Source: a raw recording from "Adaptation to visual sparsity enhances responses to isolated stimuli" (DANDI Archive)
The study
The authors image genetically targeted neurons of the motion-vision pathways in living, head-fixed Drosophila watching light and dark patterns. They ask whether and how responses depend on stimulus sparsity, that is, whether contrast changes are rare and isolated or dense. The optic lobe has repeating columns, neighbours serving neighbouring points of the visual field, and splits signals into ON (brightening) and OFF (darkening) pathways.

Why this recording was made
It is one of many, covering several cell types and flies, and was not chosen for what it shows. L1 lamina neurons (input to the ON pathway) express GCaMP6f (brighter = more calcium; genotype listed as +;UASGC6f_L1(5a);+) in a female, 2-7 days old. One optic-lobe plane; the structures in view are not labelled. Top: fluorescence. Bottom: difference from each pixel's clip median (grey none, white brighter, black dimmer). First minute of 15 min, 0 to 59.69 s, 195 frames, each averaging 4 raw frames at a stated 13 frames/s (about 0.31 s per frame; the file also carries a conflicting rate of 3), so faster events are blurred. Background subtracted, smoothed, fixed contrast. Stimulus identity and times, scale and orientation are not recorded. Speckle is photon noise; paired black and white edges may be tissue motion; faint stripes may be stray stimulus light.

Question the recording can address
Does L1 calcium signal change during this minute, and if so where, when and in which direction?

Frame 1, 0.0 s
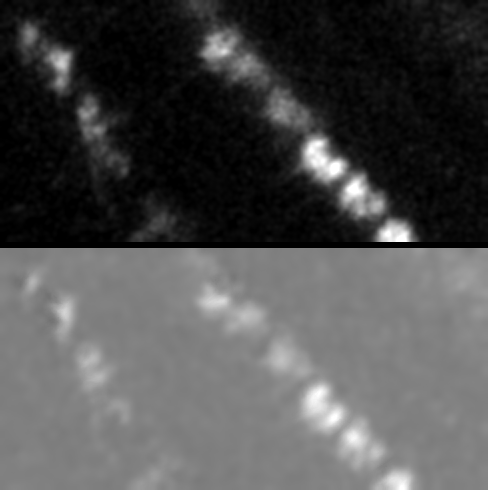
L1 neurons carry photoreceptor output from the lamina into the medulla, one cell per column. From other work, R1-R6 release histamine in light, which opens chloride channels on L1, so L1 hyperpolarizes to brightening and depolarizes, with calcium rising, to darkening. L1 terminals release glutamate, and targets such as Mi1 become ON-selective through glutamate-gated chloride channels working together with GABA receptors (PMC6845231), so an OFF-preferring cell can feed the ON pathway. L1 arborizes in medulla layers M1 and M5, so the two rows of beaded patches here are probably those two sets of terminals, each patch belonging to one or a few columns. Which row is which layer cannot be told from this plane. GCaMP6f reports terminal calcium, and the recording can show whether columns change together or separately.

At the start, calcium appears elevated in nearly all the terminals: both rows sit above their clip median, most strongly in the lower part of the brighter row, while the tissue between stays near zero. A shared rise would fit darkness or recent dimming across these columns, but this is a guess, since the stimulus is unknown and later bleaching could also make the first frame look high. Dark edges beside the upper terminals of the dimmer row suggest slight tissue displacement there.

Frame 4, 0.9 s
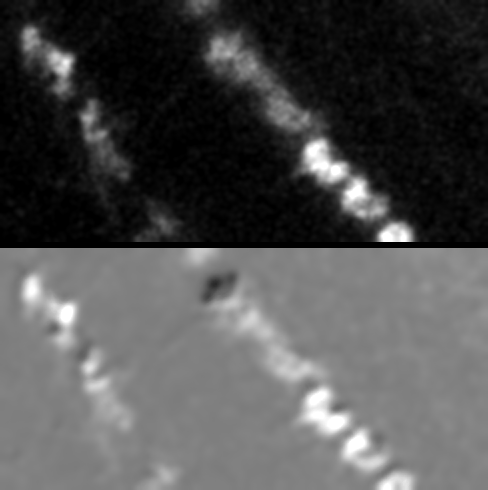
The L1 terminals show no response to a light change over this second: stray stimulus light, read from the photon noise in unlabelled tissue, stays nearly flat. Between the first two frames the tissue slips slightly along the rows, then largely holds there. Terminals in both rows gain dark edges on one side and brighter ones on the other together, as expected when the brain shifts in a head-fixed fly, probably through muscle or gut movement.

Even when the slip is followed, signal strength changes. The brighter row's middle and lower terminals gain about 5 to 20% of their median and the two ends of the dimmer row gain about 30 to 60%, while the uppermost large terminal of the brighter row loses about 20%. Opposite changes without a light step favour a tilt or depth shift over calcium, although spontaneous depolarization of some columns cannot be excluded.

White outweighs black across both rows, so the shared elevation outlasts the slip. Sustained calcium, later bleaching or a different focus could each explain it.

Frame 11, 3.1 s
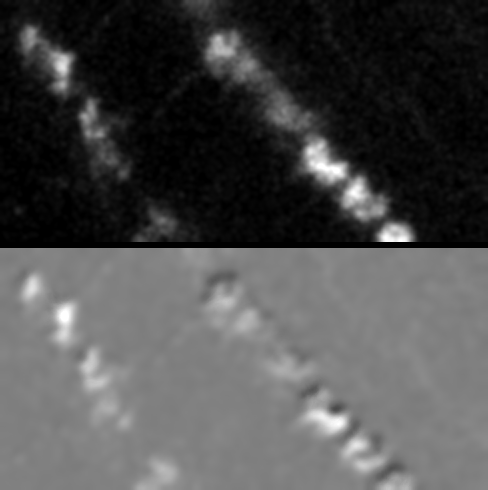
The L1 terminals of the brighter row lose part of their early elevation between 1.8 and 2.5 s, while most of the dimmer row stays 30 to 60% above its clip median. The brighter row's middle terminals fall from about 40% to 20% above theirs, and its lower ones lose 13 to 18 points. No brightening accompanies this, because stray stimulus light stays flat, so light-driven hyperpolarization does not explain it.

The tissue moves at this moment, and the lower terminals take on paired dark and bright edges that sharpen briefly at 2.8 s. The uppermost large terminal goes the other way, recovering some of its signal, and the dimmer row's lowest patch rises while its uppermost terminal falls. Such mixed changes favour a tilt or a shift in focus, possibly hiding a modest calcium change. The recovery supports the earlier reading of that terminal's dimming as displacement.

Bleaching explains this step poorly, since it should be gradual and affect both rows. The dimmer row's lasting elevation would fit L1 cells held depolarized in a dark, unchanging scene, though an absolute light level cannot be read here.

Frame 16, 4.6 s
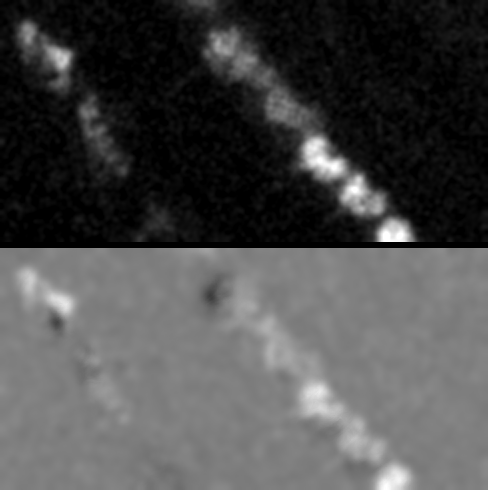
L1 calcium falls sharply in the dimmer row as the visual scene brightens, the response expected when histamine from photoreceptors hyperpolarizes L1. Little happens until about 3.7 s. Stray stimulus light, read from the photon noise in unlabelled tissue, then steps up between 3.7 and 4.3 s. By 4.3 to 4.6 s the lowest patch has dropped from about 50% above its clip median to about 15 to 25% below, and the row's middle terminals lose 15 to 45 points. Most of the fall is complete within one frame, so GCaMP6f in these terminals can report a decrease that fast.

The loss survives when the tissue's position is followed, so drift out of focus is not needed to explain it. The row's uppermost terminal dips at 4.3 s and then brightens again as the brain shifts.

The brighter row does not follow. Its middle and lower terminals rise by about 10 to 15 points while its uppermost one falls below its median. That opposite movement within one row, as the tissue shifts, suggests a tilt or depth change laid over the visual response.

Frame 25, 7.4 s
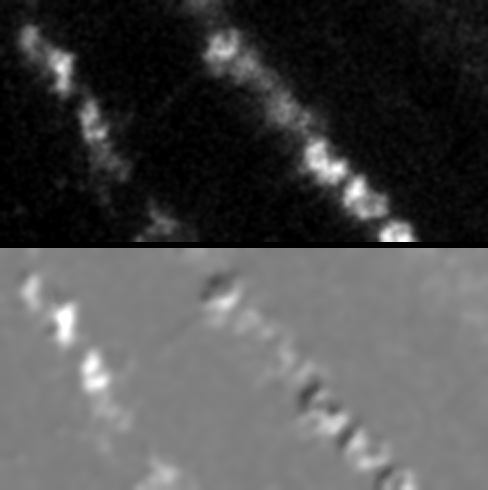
L1 in the dimmer row now follows an alternation of dark and light. When stray stimulus light drops at 5.2 s, calcium rebounds: the middle terminals and the lowest patch climb from below their clip medians to about 30 to 40% above them by 5.5 s. The light returns at 6.2 s and they fall again, the lowest patch to about 40% below by 6.8 s. The light goes off once more at 7.1 to 7.4 s, and within one frame they jump to about 60 to 70% above. L1 thus depolarizes to dimming and hyperpolarizes to brightening, as in other work.

The brighter row does something else. Its middle and lower terminals rise from 4.0 s through both a light and a dark phase to a peak near 5.8 s, then decline through the next light and dark phases alike, while its uppermost terminal sits low. Because this slow hump ignores the light and is reversed in one terminal, a change in depth or tilt explains it better than calcium. The same slow change probably adds to the signal of the dimmer row's end terminals.

By 7.4 s the tissue has also slipped, giving the brighter row paired edges.

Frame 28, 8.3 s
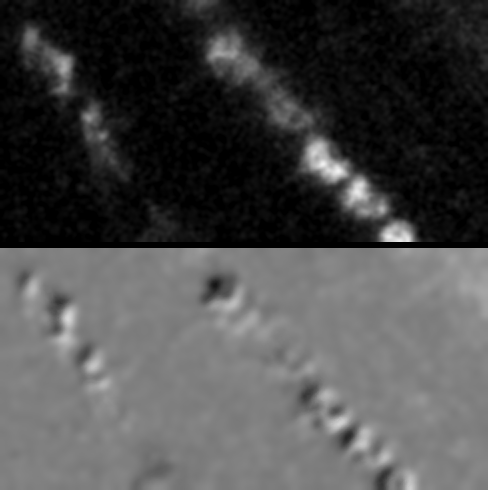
L1 calcium in the dimmer row relaxes after its response to dimming and then falls when light returns. From their peaks at 7.4 s the middle terminals and the lowest patch sink part of the way by 8.0 s while the scene is still dark, as in a transient OFF response. Stray stimulus light then steps up again at 8.3 s. In that same frame the lowest patch drops from about 20% above its clip median to 30% below, the middle terminal next to it goes from about 40% to 10% above, and only narrow bright flanks beside dark ones remain along the row.

Sideways movement explains this poorly. The brighter row slips and then returns by 8.3 s to nearly the edge pattern it had at 7.4 s, yet the dimmer row is much weaker. The brighter row's lower terminals lose only 5 to 8 points, continuing a slow decline that began before the light step; its uppermost terminal dims by about 16 points, which could include a small calcium fall.

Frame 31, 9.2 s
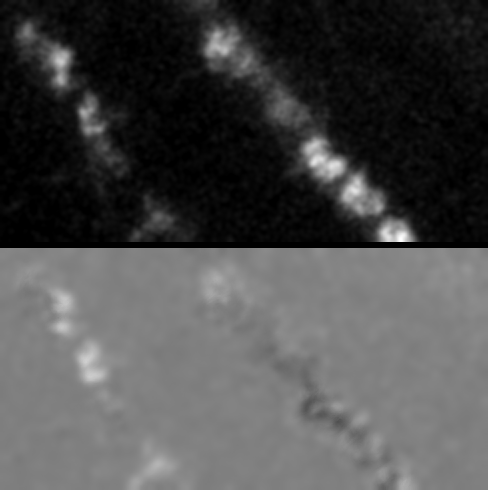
L1 calcium in the dimmer row stays low through a light phase and rises as soon as it ends. Stray stimulus light remains up until 8.9 s, with the lowest patch about 30% below its clip median and the middle terminals near theirs. By 9.2 s the light is off and, within one frame, the lowest patch stands about 50% above and the middle terminals about 20 to 40% above, as whole patches with few dark edges. Depolarization by dimming across these columns accounts for this. Both rows slip slightly at the same step, but the rise remains when position is followed, and it has the same sign and size as the two previous light-offs.

The brighter row does not join. Its middle and lower terminals complete the slow decline that began near 6 s, falling slightly below their medians by 8.9 s and barely changing at light-off. That decline spans light and dark phases, so a depth change, perhaps with some bleaching, fits better than hyperpolarization. Its uppermost terminal rises with the light-off by a few per cent, the only hint that this row responds.

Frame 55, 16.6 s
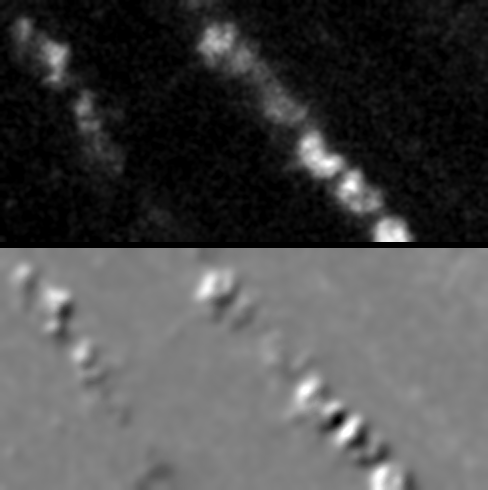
L1 calcium in the dimmer row rises and falls with each cycle of a flashing scene. Stray stimulus light goes on for about a second and off for about a second, near 10.2, 12.3, 14.5 and 16.3 s for the onsets. The terminals peak in the dark phases, near 9.5, 11.4, 13.5 and 15.7 s, and sink within one to two frames of each onset, a period of about 2.05 s. The swing is largest in the lowest patch, about 80% of its median, about 45% in one middle terminal, and 15 to 30% elsewhere. Depolarization by dimming, alternating with hyperpolarization by brightening, produces this. Tissue position drifts independently of the cycle, so rhythmic depth movement is an unlikely cause.

The brighter row hardly takes part: its uppermost terminal follows by about 5%, the rest by 3% or less. Its dip near 13.2 s does not match the light, since the dimmer row is already recovering then.

A faint process running from the upper end of the brighter row to the middle of the dimmer row may be an L1 axon linking its two arbors. If so, the arbors are offset along the rows, and much of the brighter row has partners outside the plane shown.

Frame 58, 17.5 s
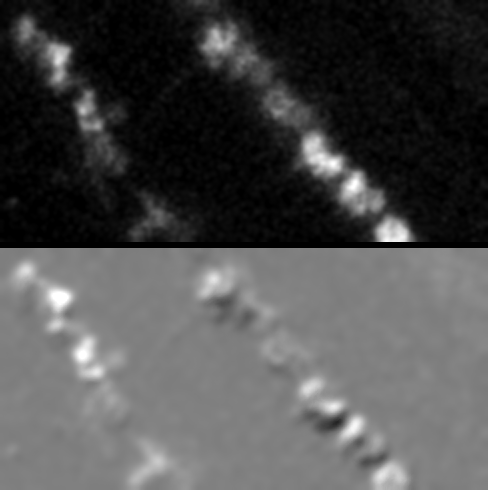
L1 calcium rises in the dimmer row as another light flash ends. Its terminals change little until 16.9 s, while the light is on, begin to recover at 17.2 s as stray stimulus light falls, and by 17.5 s stand well above their clip median along the whole row. The lowest patch goes from about 45% below its median to about 75% above, a branched bright structure, and a faint patch appears beside the middle terminals. Dimming that depolarizes L1 across these columns explains a rise this quick, given GCaMP6f's fast onset. The newly visible branches are then probably fine neurites made visible by calcium, as they have been at each light-off.

The brighter row follows hardly at all: its terminals gain at most about 5%, and the lower ones mainly change their paired edges as the tissue slips. If the rows are arbors of the same kind of cell, either the brighter row's columns look at a part of space the stimulus barely reaches, or its arbors show much smaller calcium changes.

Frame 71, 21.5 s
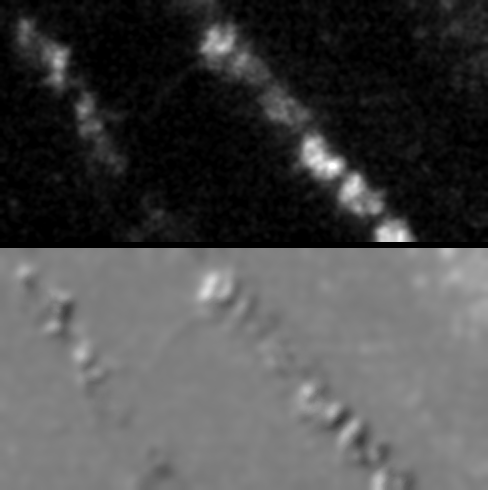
L1 calcium in the dimmer row stays raised for more than three seconds of darkness and falls when light returns. Stray stimulus light remains at its low level from 17.5 to 20.9 s. Through this time the upper and middle terminals keep about 20 to 55% excess, except the uppermost, which sinks toward its clip median, and the lowest patch decays gradually from about 75% to 17%. This is a transient OFF response followed by a sustained part, as in other work, where L1 calcium carries both contrast and lasting luminance (PMC8967382). At 21.2 to 21.5 s the light comes back and all lose their excess; the lowest patch drops to 40% below its median.

The brighter row again does not follow: its uppermost terminal stays slightly elevated, and its lower terminals mainly keep paired edges. At 21.5 s faint stripes of stray stimulus light appear, and patchy signal flares beyond that row. The flare coincides with the brightening, so it may come from other labelled tissue that responds to light onset, but its identity is unknown.

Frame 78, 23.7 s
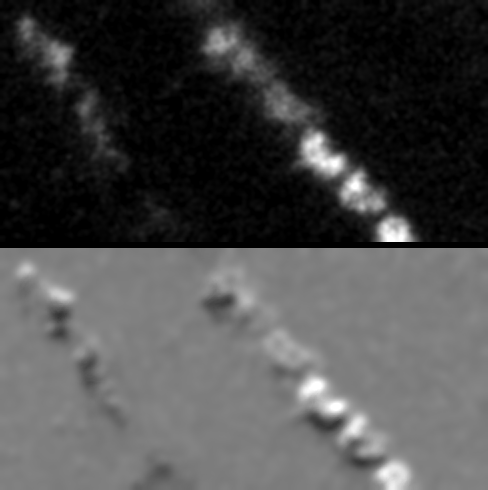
L1 calcium stays low in the dimmer row, prolonging the fall that ended the plateau, because the scene remains lit. Stray stimulus light holds steady, above its level in darkness but below that of the earlier flashes. The lowest patch sinks to about 55% below its clip median and stays there, and the row's middle and lower terminals drift to about 20% below theirs by 23.7 s; the upper ones keep a small excess until 22.5 s and then settle near their median. Sustained hyperpolarization in light would produce this. The patchy signal beyond the brighter row has faded by 22.2 s, yet the lowest patch does not recover, so whatever produced that signal does not hold the patch down.

The step at 23.7 s is mainly movement. Terminals in both rows gain bright edges on one flank and dark edges on the opposite one, and the probable axon becomes hard to trace. The brighter row's middle and lower terminals gain about 10 to 17 points while its uppermost one loses about 9, with no change in light, so a tilt or depth shift explains it better than calcium.

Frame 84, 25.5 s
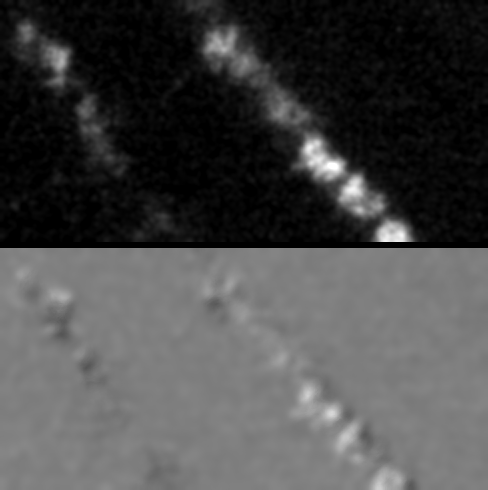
L1 in the dimmer row begins to recover from its response to the light step while the scene stays evenly lit: the lowest patch, still about 30 to 50% below its clip median at the start, regains some signal by 25.5 s. This would fit a contrast transient relaxing toward a steady luminance level. The row's other terminals keep weak paired edges, the middle one still about 15% below its median, and none returns to the earlier plateau.

The brighter row's middle and lower terminals stay modestly above their median, 10 to 20% at 24.0 s and 5 to 8% at 25.5 s, even when position is followed. That excess is probably not a visual response. Stray stimulus light does not change, the row's uppermost terminal moves the opposite way, dipping below its median and partly returning, and the decline accompanies the brain settling after a slip. A small lasting tilt explains the pattern best. The probable axon is faintly traceable again from 24.0 s, consistent with a brief focus shift at 23.7 s.

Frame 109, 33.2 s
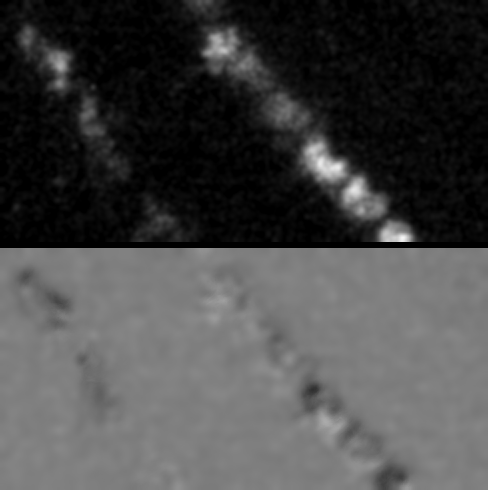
L1 calcium rises briefly along the dimmer row at 26.8 to 27.1 s, then settles into a low, steady state. The uppermost terminal brightens first, to about 50% above its clip median at 26.8 s; the upper, middle and lower terminals and the lowest patch reach 25 to 40% above at 27.1 s. By 27.4 s most have fallen back, and the patch then undershoots to about 50% below. A narrow dark feature crossing the visual field would do this, depolarizing neighbouring columns in turn and hyperpolarizing them as light returns. Another L1 fly, recorded from its start, shows a rise at the same moment, so rocking tissue is an unlikely cause.

The brain also moves: the brighter row's middle and lower terminals rise 13 to 26% at 26.8 s as its uppermost one falls, which fits a tilt.

Patchy signal beyond the brighter row peaks at 28.0 s, after the rise has passed. From 29.5 to 33.2 s the dimmer row sinks about 10 to 30% below its median, while the lowest patch returns to its own. Sustained light, slow bleaching or drift could each contribute.

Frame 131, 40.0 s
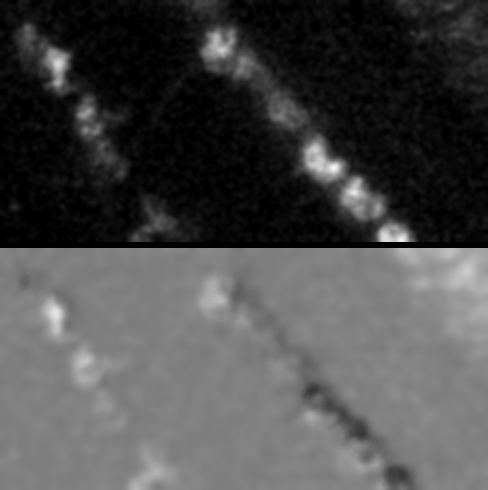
L1 calcium stays low and steady through 39.1 s and then rises abruptly in the dimmer row at 40.0 s. Until then the row's terminals remain about 15 to 35% below their clip median under steady light, with the lowest patch near its own. At 40.0 s the upper, middle and lower terminals stand about 20 to 30% above and the branched lowest patch about 50% above, while the uppermost terminal is still below its median. Bleaching alone therefore cannot explain the low level.

Depolarization by a brief local dimming is the best explanation. Two other L1 flies given what appears to be the same sequence show a dimmer-row rise within a frame or two of this moment, which movement of one brain would not produce. The brain here shifts only slightly; the brighter row's dark outer flank comes from that shift and from small losses, and no calcium rise is visible there.

Diffuse signal beyond the brighter row grows from 39.1 s and peaks at 39.7 s, before the dimmer row rises. It is probably other labelled tissue responding to the same stimulus rather than a marker of focus.

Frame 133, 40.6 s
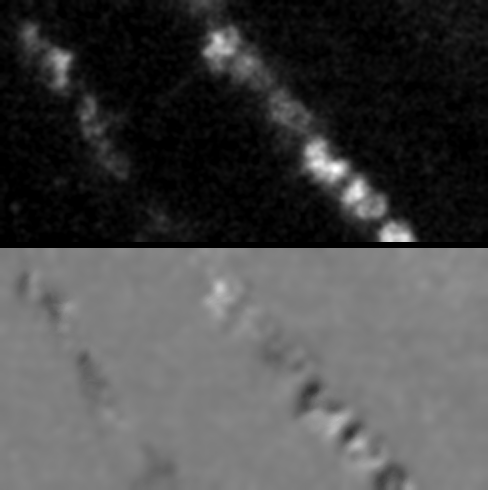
The calcium rise in the dimmer row passes to its last column and ends. At 40.3 s the uppermost terminal brightens to about 13% above its clip median, after being below it a frame earlier, while the terminals that led have already fallen. The lowest patch drops from about 50% above its median to 29% below by 40.3 s and 39% below by 40.6 s, an undershoot beneath its level before the rise.

A dark feature travelling across the visual field would give this order: it reaches the columns of the lowest patch and middle terminals first and the uppermost terminal last. The light that follows it would hyperpolarize L1 and drive calcium below baseline. That active fall also explains why the signal has no slow tail; GCaMP6f in these terminals drops within about one frame when light comes on.

The brighter row's uppermost terminal stays slightly raised and its lower ones mostly show paired edges as the tissue settles, so that row takes no clear part. The mottled signal beyond it fades over several frames, more slowly than the dimmer row.

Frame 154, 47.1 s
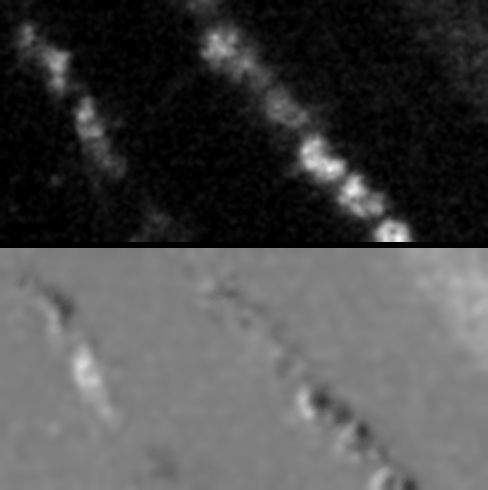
L1 calcium shows no clear response until 46.8 s, when a brief rise starts at the lowest patch and moves up the dimmer row. Before that the row stays near or below its clip median under steady light. The lowest patch jumps to about 57% above its median at 46.8 s. At 47.1 s it has already dropped to about 30% below, and the middle and lower terminals stand 30 to 45% above as whole patches, while the upper ones have not yet risen. Successive local depolarizations, as from a dark edge or bar crossing neighbouring columns, would produce this, and another L1 fly shows the same order at the same time.

The brighter row's changes look different. At 43 to 44.6 s its middle and lower terminals rise by up to 14% as its uppermost one darkens, and at 46.2 s they fall 10 to 20% below their medians. Light is steady at both times and the uppermost terminal does not move with the rest, so a tilt or depth shift is likelier than calcium.

Diffuse signal beyond that row returns from 46.5 s, overlapping the dimmer row's response.

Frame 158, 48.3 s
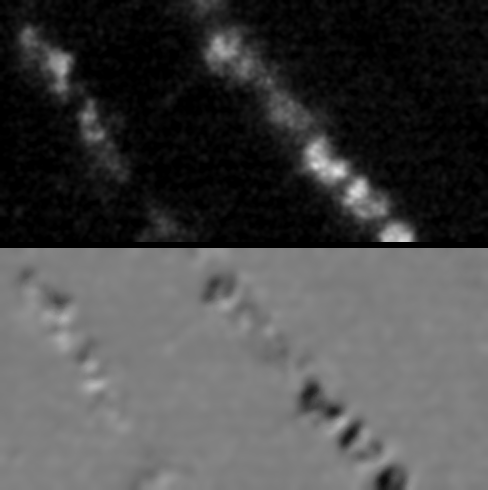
The calcium rise in the dimmer row completes its passage to the upper columns and ends. At 47.4 s the upper terminals brighten as whole patches to about 30 to 35% above their clip medians, the middle and lower ones have lost most of their excess, and the lowest patch is at its deepest, about 50% below. By 48.0 s nearly all are close to their medians. A dark feature moving across the visual field would depolarize neighbouring L1 cells in this order, and the light that follows it would cut each response short and leave the undershoot, so the quick drop does not count against calcium. The diffuse signal beyond the brighter row fades more slowly than any of these terminals, so it does not track their focus.

At 48.3 s the tissue slips along the rows. The brighter row's terminals lose about 5 points and take on dark edges, while the dimmer row shows mostly paired edges and its lowest patch keeps recovering. With light unchanged, this is movement rather than a shared calcium fall.

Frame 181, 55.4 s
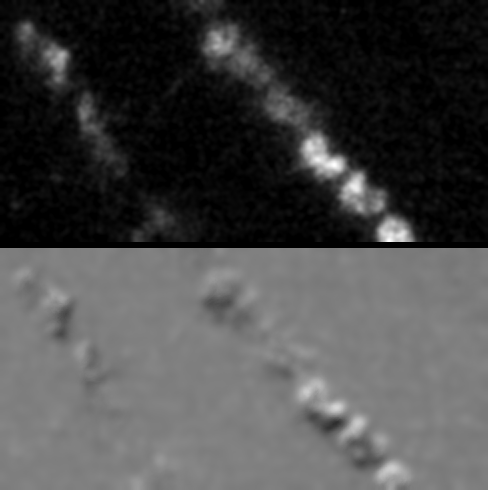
L1 calcium shows no clear change shared by both rows over these seven seconds; stray stimulus light is steady, and the larger signals come and go with the brain's position. The slip along the rows is greatest at 48.6 to 48.9 s and returns in part near 50.5 to 50.8 s. The brighter row's lower terminals are darkest at 49.2 s, about 20 to 25% below their clip median, while the dimmer row gains strong paired edges. By 51.7 to 52.0 s the brighter row is back in place and that loss is gone, so it was displacement with some depth change rather than calcium.

The uppermost terminal of the brighter row dims to about 20% below its median at 51.7 to 52.3 s, then regains only about half of this, remaining about 10% below from 52.9 s on. With no change in light, an incomplete return of focus is the likeliest cause.

At 52.9 to 54.2 s, with the brain near its usual position, both rows otherwise lie close to their medians, so strong progressive bleaching is unlikely. By 55.4 s the tissue slips the opposite way, giving terminals in both rows reversed edges.

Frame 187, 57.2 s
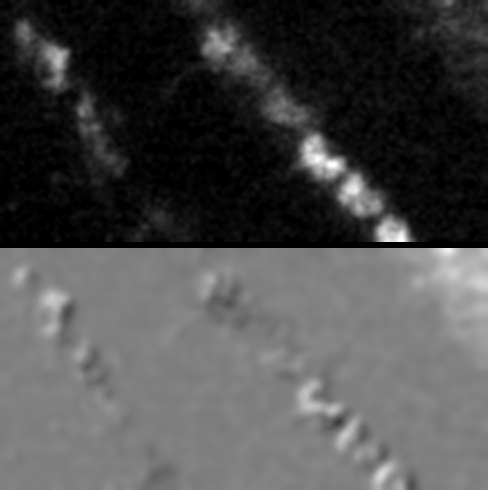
L1 calcium rises briefly in successive columns of the dimmer row. Its upper terminals brighten abruptly at 56.3 s, its middle and lower ones reach 50 to 65% above their clip medians at 56.6 s, and its branched lowest patch peaks at 56.9 s, by which time the others are back near their medians. A dark edge or bar crossing the visual field would depolarize neighbouring L1 cells in this order, the reverse of the one at 46.8 to 47.4 s. Another L1 fly shows the same order at nearly the same time, and a third shows a rise then, so rocking tissue is unlikely. The drop within about one frame fits light returning behind the dark feature: the lowest patch does not merely recover but undershoots to 30% below its median by 57.2 s.

The brighter row does not join the sweep. Its lower terminals keep paired edges, with only a few per cent change in signal.

Diffuse signal beyond that row appears at 56.3 to 56.6 s and keeps growing to 57.2 s, after most of the dimmer row has faded. It is probably other tissue responding later in the same stimulus, not a marker of focus.

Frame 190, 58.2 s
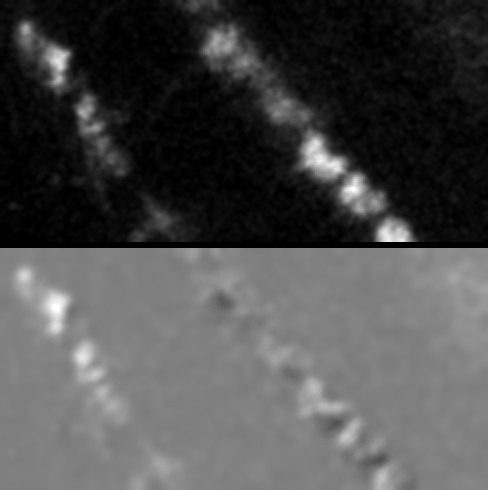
L1 calcium rises across the whole dimmer row at 58.2 s because the scene goes dark. Stray stimulus light, steady until now, drops between 57.8 and 58.2 s, and in the same frame all the visible terminals brighten almost together, to about 30 to 60% above their clip medians. The branched lowest patch climbs from about 40% below its median at 57.5 s, through near it, to about 30% above. Wide-field dimming depolarizes all these columns at once, in contrast to the column-by-column rise at 56.3 to 56.9 s. Two other L1 flies rise at the same point of the sequence.

Movement does not explain it: the brighter row slips at 57.5 s but by 58.2 s is back near its 57.2 s edge pattern. That row shows no clear rise in its lower terminals, and its uppermost one gains about 6 points. A fine process appearing below the dimmer row is probably a neurite made visible by its calcium.

The diffuse signal beyond the brighter row fades as the dimmer row rises, so it does not mark a focus shift that brightens these terminals.

